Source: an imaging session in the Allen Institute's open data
# The legs answer first: inhibitory neurons of visual cortex in a mouse that lunges at new pictures

This mouse was being trained to lick when a picture changed. By the last third of its session it did so in time on only 9% of changes, and seemed to have stopped attending. Its legs said otherwise. A quarter of a second after most changes it drove the running wheel sharply forward, and it kept doing so long after its registered licks had faded.

That habit was mirrored in the inhibitory neurons of its primary visual cortex. Their response to a new picture was about two and a half times their response to a repeated one, and the excess was only half as large when the mouse did not lunge. One group of cells signalled a change at similar strength whether or not the mouse acted. Another group, closely tied to movement, responded far more when a lunge was coming, and did so before the wheel turned.

## The circuit and the experiment

Inhibitory neurons are a minority of cortical cells, and they control when and how strongly their excitatory neighbours fire. Other work divides them into families. Parvalbumin cells inhibit the cell bodies of excitatory neurons, somatostatin cells inhibit their dendrites, and VIP cells mainly inhibit other inhibitory cells. A further family lives chiefly in layer 1. Here the calcium indicator jGCaMP8s was targeted to all of them, so no cell's family is known.

The animal was a seven-month-old male, head-fixed on a wheel. A two-photon microscope followed 770 cell bodies for an hour, about 9.5 times a second. They lay in eight planes, each 400 µm wide, from 40 to 390 µm deep, or roughly from layer 1 to layer 4.

One of eight natural pictures flashed for 0.25 s every 0.75 s, with grey between. After ten or more flashes it changed, and a lick within about 0.75 s earned water. This is the first stage of the training sequence to use natural pictures, though how many days this mouse had spent on it is unknown. There were 284 changes. Fourteen came with free water, and the mouse earned water on 80 of the other 270.

The cells sit in a glowing mesh of inhibitory axons and dendrites, the neuropil, which flickered with the pictures about 80% as strongly as the cell bodies did. A cell's activity here therefore means what it showed over and above its surroundings. A milder allowance, which discounts only part of the neuropil, is quoted where it matters. Sizes are in flash units: one unit is the average response to a much-repeated picture, 0.1 to 0.3 s after it appears. For a subgroup of cells, change responses are given relative to that group's own repeat response.

## 1. The lunge outlasted the lick

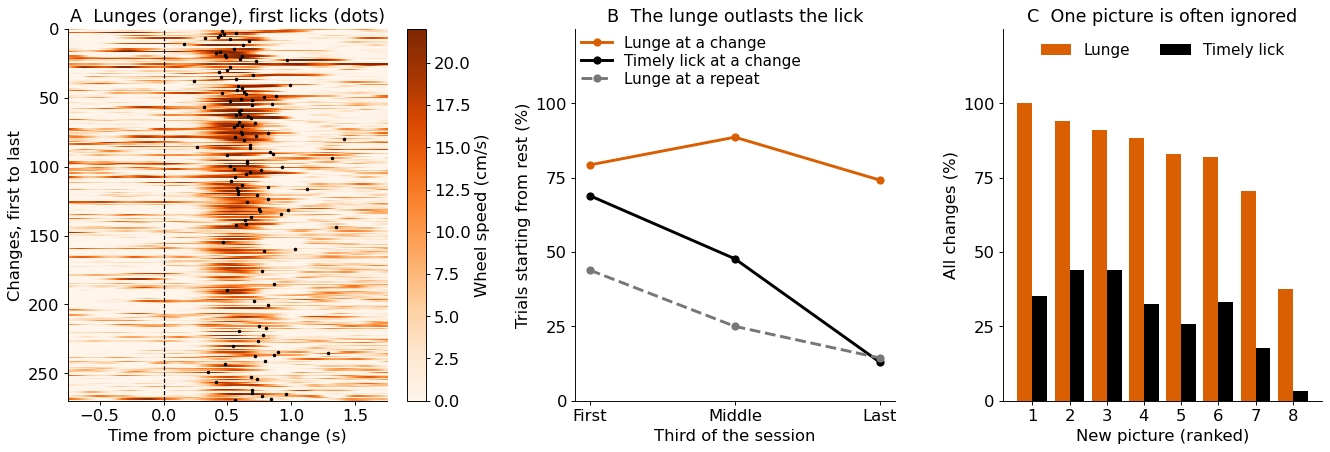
A lunge here means wheel speed above 5 cm/s between 0.2 and 0.8 s after a picture appeared. Ongoing running can pass for one, so the half of changes that found the mouse at rest are the cleanest test. From rest, the typical lunge at a change began at 0.25 s and peaked at 18 cm/s. The first lick on rewarded trials came much later, at 0.57 s. All but one of the 80 earned rewards came with a lunge.

The two acts separated as the hour passed. On changes from rest, timely licks fell from 69% in the first third to 13% in the last. Lunges barely fell, from 79% to 74%. Lunges at repeated pictures dropped from 44% to 14%, so the legs became more selective while the score collapsed. Of 63 changes from rest with no registered lick at all, 39 drew a lunge, against 15% of comparable repeats. Many apparent misses were thus changes that the brain had detected.

One picture was an exception. Changes to it drew 12 lunges and one timely lick in 32 tries, whereas changes away from it drew 31 lunges in 33. The mouse was therefore not responding simply to the difference between two pictures. Similar asymmetries occur in other mice on this task, and a model with fatiguing synapses partly reproduces them (Hu et al., 2021, PLoS Computational Biology).

My guess is that the lunge is a learned reach for the spout, since 92% of lick bouts began with the wheel above 5 cm/s. Thirst may have waned, but the mouse still licked promptly at all nine free rewards in the second half. Some licks probably went unrecorded: the sensor was silent from 0.5 to 2 s after 72 of the 80 earned rewards, when the mouse was presumably drinking. The falling score may therefore overstate how far licking itself declined.

## 2. Each flash recruited most inhibitory cells and suppressed very few

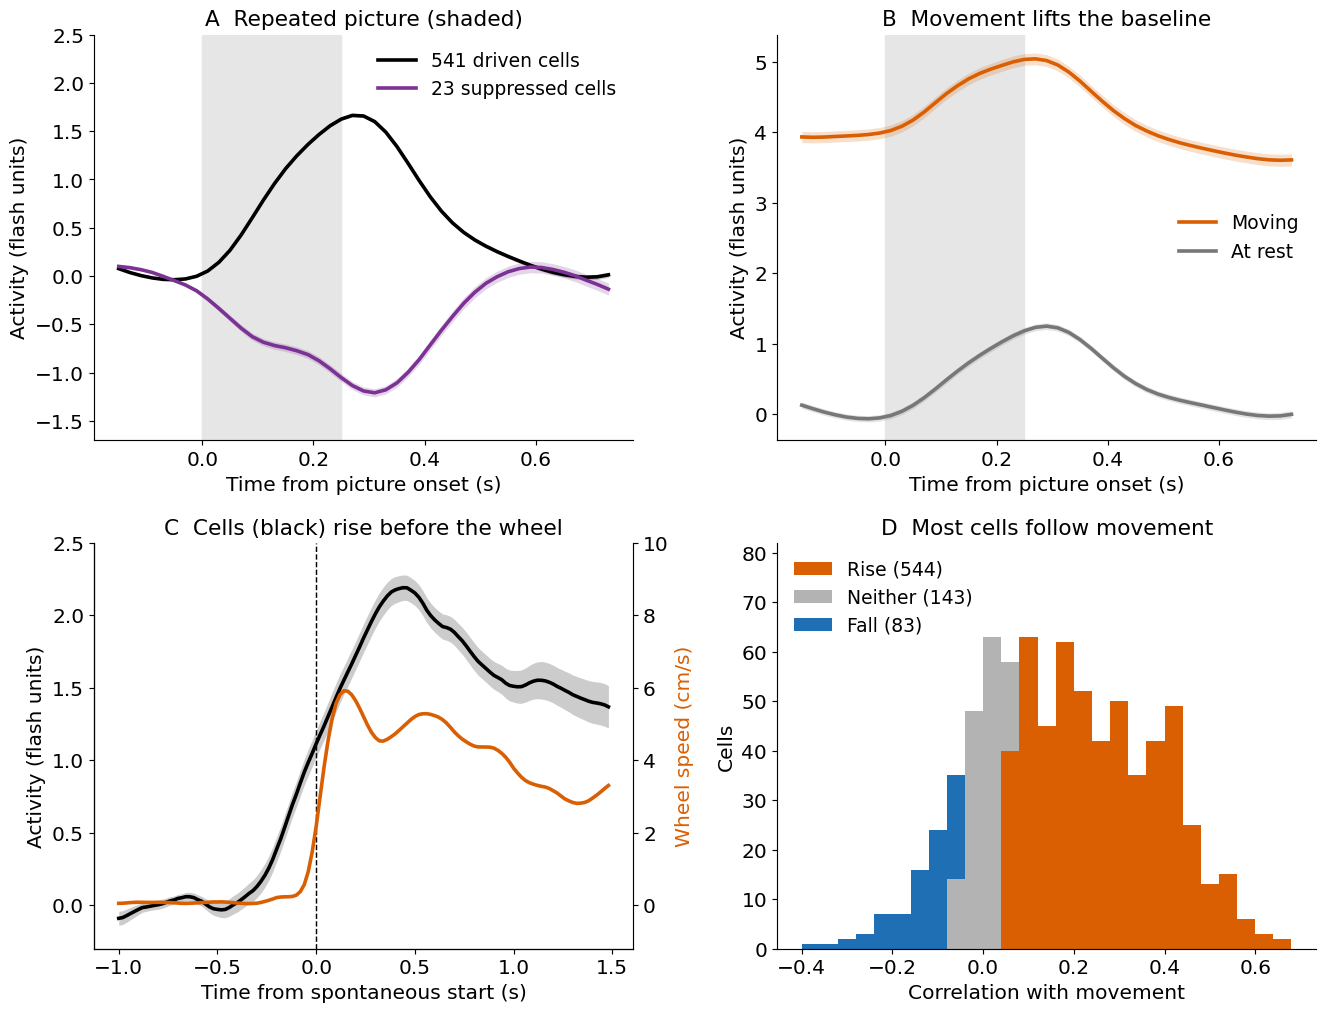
Repeated pictures drove 541 cells, 70% of the total, where about five would pass by chance. This is a cautious count: with the milder allowance for neuropil it becomes 97%. The population began to rise within about 70 ms, peaked near 0.28 s, and was halfway down by 0.4 s (panel A). Between 63% and 84% of cells were driven in every plane from 93 µm down. In the dim top plane the share was 37%.

The response was dense. About two thirds of driven cells had a positive average response to all eight pictures. Their median sparseness was 0.25, on a scale where 0 means equal responses to every picture and 1 means a response to only one. Broad tuning is well established for parvalbumin cells, which pool input from many excitatory neighbours, although each most strongly inhibits those that share its preferences (Znamenskiy et al., 2024, Neuron). Such pooling probably explains the dense response here.

Large isolated calcium events were seldom visible. In 68% of cells no transient stood clearly above the noise all hour, and only 20 cells produced 60 or more. This largely tracked brightness: almost all of the dimmest quarter of cells showed none, against under a quarter of the brightest. One cell at 93 µm gave 113 transients, each about a second wide, bunched into episodes: the median gap was 8 s and the mean 29 s. The quiet traces do not imply silent cells. One spike in a fast-spiking interneuron raises this indicator's brightness by only about 3% (Zhang et al., 2023, Nature), too little to see here.

Just 23 cells, 3%, dipped during the picture and recovered in the grey, and only six of them did so under the milder neuropil allowance. None lay in the top two planes. They were unusually tied to movement, with a median correlation of 0.38 against 0.16 for other cells.

That combination suggests VIP cells. In well-trained mice, 60% of VIP cells are suppressed by familiar pictures and ramp up between them, whereas novel pictures drive them (Garrett et al., 2020, eLife). The scarcity of suppressed cells here could mean that these pictures were not yet thoroughly familiar. That is a guess, since the number of VIP cells in the sample is unknown.

## 3. Inhibitory cells rose with movement, before the wheel turned

The mouse moved about half the time, in bouts with a median length of 2 s. Movement raised the activity of 544 cells, 71%. The strength of this link varied widely between cells (panel D), but it was a stable trait: the cells' values in the two halves of the session correlated at 0.94. Another 83 cells fell relative to their surroundings. Only 15 cells fell under the milder neuropil allowance, so outright suppression by movement was probably rare.

Movement mainly added a pedestal (panel B). Activity between flashes stood 3.9 flash units higher during movement than at rest, or 3.3 after allowing for picture and time in the session. Calcium accumulates during sustained firing, so this is not a ratio of firing rates. The flash response on top was unchanged, at 0.99 while moving and 0.98 at rest. This average hid some diversity. Movement enlarged the flash response in 28 cells and reduced it in 38, and the neuropil's response shrank by about 15%.

The cells also led the wheel. At 106 spontaneous starts, away from changes and licks, they began to rise about 0.2 s before the wheel reached 2 cm/s (panel C). They were already about halfway to their peak at that moment. Starts tended to follow a flash, but the lead remained with the flash response removed. Jolting of the brain by running is an unlikely cause of so early a rise, although earlier shifts of posture could have gone unseen.

Locomotion is known to activate VIP, somatostatin and parvalbumin cells alike during visual stimulation (Pakan et al., 2016, eLife). The lead seen here suggests an internal signal of arousal or motor preparation, perhaps from cholinergic or frontal inputs. Neither was recorded.

Two groups matter in what follows, both defined only by their activity during repeated pictures. The 271 strong followers correlated with movement above 0.25. The 226 non-followers showed no reliable rise with movement beyond that of their surroundings, and were typically only half as bright. They are the two ends of a continuum and need not be distinct cell types.

## 4. A new picture boosted inhibitory cells even when the mouse kept still

The first flash of a new picture evoked 2.55 flash units. The response was larger than to the preceding repeat in 83% of cells. The increase was individually reliable in 185 cells, and no cell showed a reliable decrease. Every depth took part, with ratios between about two and three. The extra rise was confined to that one flash: the second added 0.85 units, on a still raised baseline, and the third added 1.0.

Part of this boost needed no action. On the 51 changes without a lunge the population gave 1.76 units. On the 14 changes during which the wheel stayed essentially still throughout, it gave 1.8.

The likely mechanism is adaptation specific to the picture. Repetition weakens the pathways that one picture uses, and a new picture arrives through fresher ones. Synaptic depression of this sort can support the task in models (Hu et al., 2021). These inhibitory cells may simply inherit the effect from the excitatory cells that drive them. A separate signal of surprise cannot be excluded, because every new picture was both fresh and relatively unexpected.

## 5. The cells that followed movement also foretold the lunge

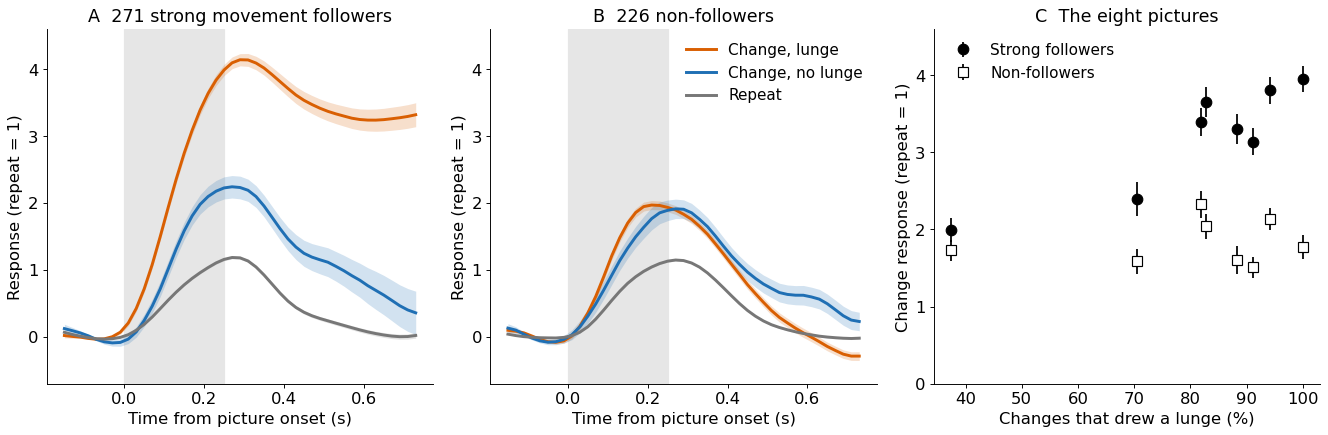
On the 219 changes with a lunge the population gave 2.76 units, a full unit more than without one. Given one trial of each kind, the lunge trial had the larger response 83% of the time. Allowing for the pictures involved, prior speed and time in the session left a gap of 0.6 units. The level of activity just before the change predicted little.

The difference was unevenly shared. Strong followers gave 3.5 times their repeat response with a lunge and 1.95 times without. Non-followers gave 1.9 and 1.6, a difference within chance. The groups had broadly similar responses to repeats, and the contrast held among bright cells alone. It is one of degree, however. Under the milder neuropil allowance non-followers also showed a reliable gap, about 0.35 against 0.9 in strong followers.

The ordinary lead-up to movement explains part of the gap. Over the equivalent interval around a spontaneous start, strong followers rose by 1.7 units and non-followers not at all, much as on lunge trials. But the closest comparison is a lunge at a repeated picture. From rest, lunges matched in timing and speed came with 0.5 extra units at a repeat and 1.0 at a change. In strong followers the extra was 1.0 and 1.8 times their repeat response. By this test movement accounted for only about half.

The ignored picture also divided the groups. In non-followers its arrival evoked 1.7 times the repeat response, close to the 1.85 for other pictures. In strong followers it evoked 2.0 against 3.4. Across the eight pictures, lunge rate tracked the strong followers' response (correlation 0.90) better than that of the non-followers (0.14, or 0.64 under the milder allowance). So this patch of cortex registered the changes that the mouse tended to let pass, though more weakly than the rest.

Timing also goes against a purely motor reading. Lunge trials already differed within the first 135 ms, at 1.1 units against 0.6, which is very early for feedback from a decision. About half of that early gap went with which pictures were shown. Nor was the change signal fixed: in non-followers it declined over the hour, from 2.1 to 1.6, although lunges persisted and their repeat response held steady.

Both groups probably share a visual change signal, with a signal for impending movement added mainly to one. The remainder could be a stronger visual volley that helps to launch the lunge, or a burst of arousal when the mouse notices a change. This session cannot settle the direction of cause. It does show that activity preceding the lick, or even the wheel, need not be purely sensory.

## 6. Broadly tuned cells identified the picture, and their calcium lagged behind it

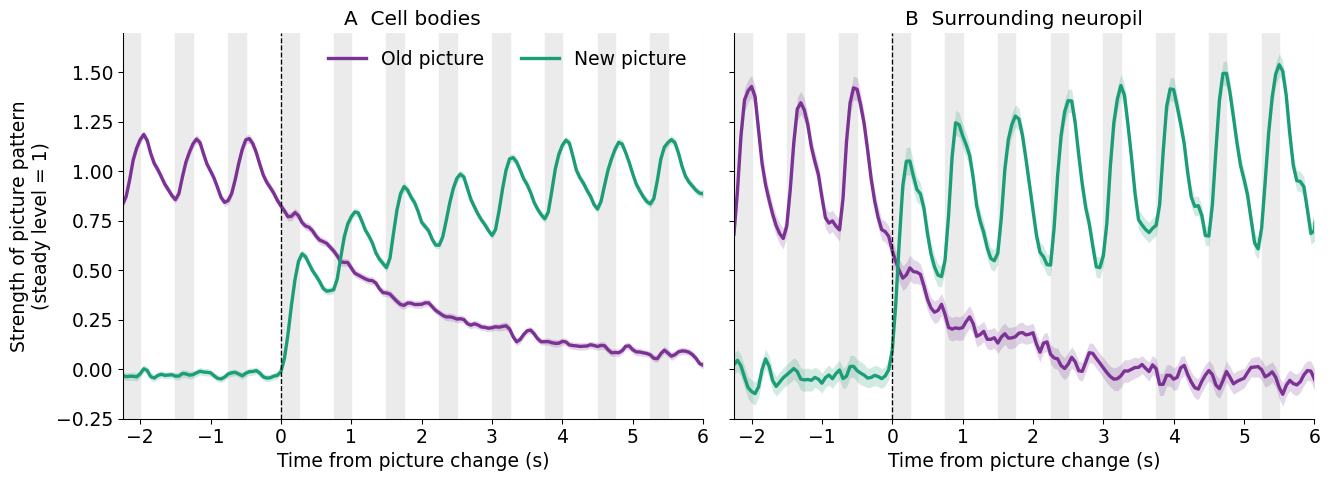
Responding to everything did not make the cells interchangeable. In 657 of them, 85%, the sustained level of activity depended on which picture was repeating, even after allowing for movement. Each picture was the favourite of between 52 and 123 cells. Together the cell bodies identified the picture on 98% of repeated flashes held out for testing, where chance is 12.5%. That signal had built up over several flashes, and the rise evoked by one flash alone gave 45%. The cells did equally well at rest and in motion, and patterns from one half of the session worked in the other at 95% or better.

The pattern outlasted the picture. Late in the grey gap it still gave the right answer 96% of the time. During the first flash of a new picture, the cell bodies pointed to the old picture on 77% of changes and to the new one on only 17%. The old pattern faded with a time constant of about 1.9 s. The new pattern overtook it at 0.85 s, after the mouse had usually lunged.

This looks like the short-term memory that the task requires, but a slowly clearing component of calcium is the more probable cause. The old pattern decayed smoothly, with no sign of being erased by the new picture, and at much the same rate on changes without a lunge. In the neuropil, whose thin processes should clear calcium faster, the new pattern took over within about 0.1 s, though a weaker tail remained. Even in the cell bodies, the fresh rise on the first flash pointed to the new picture on 67% of changes and to the old on 2%. The input switched promptly, and the cell bodies probably held a running sum of their last few seconds of firing. Electrical recordings would be needed to show any firing that persists through the grey.

## 7. Inhibitory cells dipped as the mouse paused after water

Between about 2 and 3.5 s after a rewarded change, the population fell 0.8 units below its earlier level. The fall was reliable in 188 cells, while 20 rose. After 44 changes on which the mouse licked but earned nothing, mostly by being late, the population instead stood 0.8 units higher.

Much of this contrast follows from the mouse pausing after a reward. The cells that followed movement most closely fell furthest, and wheel speed accounted for about half of the dip. The fall was 1.5 units when the mouse had been moving before the change, and only 0.2, within chance, when it had been at rest. The remainder could reflect a calmer state during drinking, but the evidence for a specific reward signal is weak.

## What this session adds

In this mouse, the upper layers of visual cortex met each picture with a broad pulse of inhibitory activity that nonetheless carried the picture's identity. Novelty relative to the last flash enlarged that pulse by about three quarters without any lunge. Changes that drew a lunge added about as much again, chiefly in the cells that followed movement at other times. The same movement at a repeated picture came with only half of that addition.

These results come from one hour in one animal, with no measure of pupil size or excitatory activity. They cannot say whether excitatory cells ended up more inhibited, since some of the recruited cells inhibit other inhibitory cells. The clearest open question is whether strong followers and non-followers belong to different molecular families.

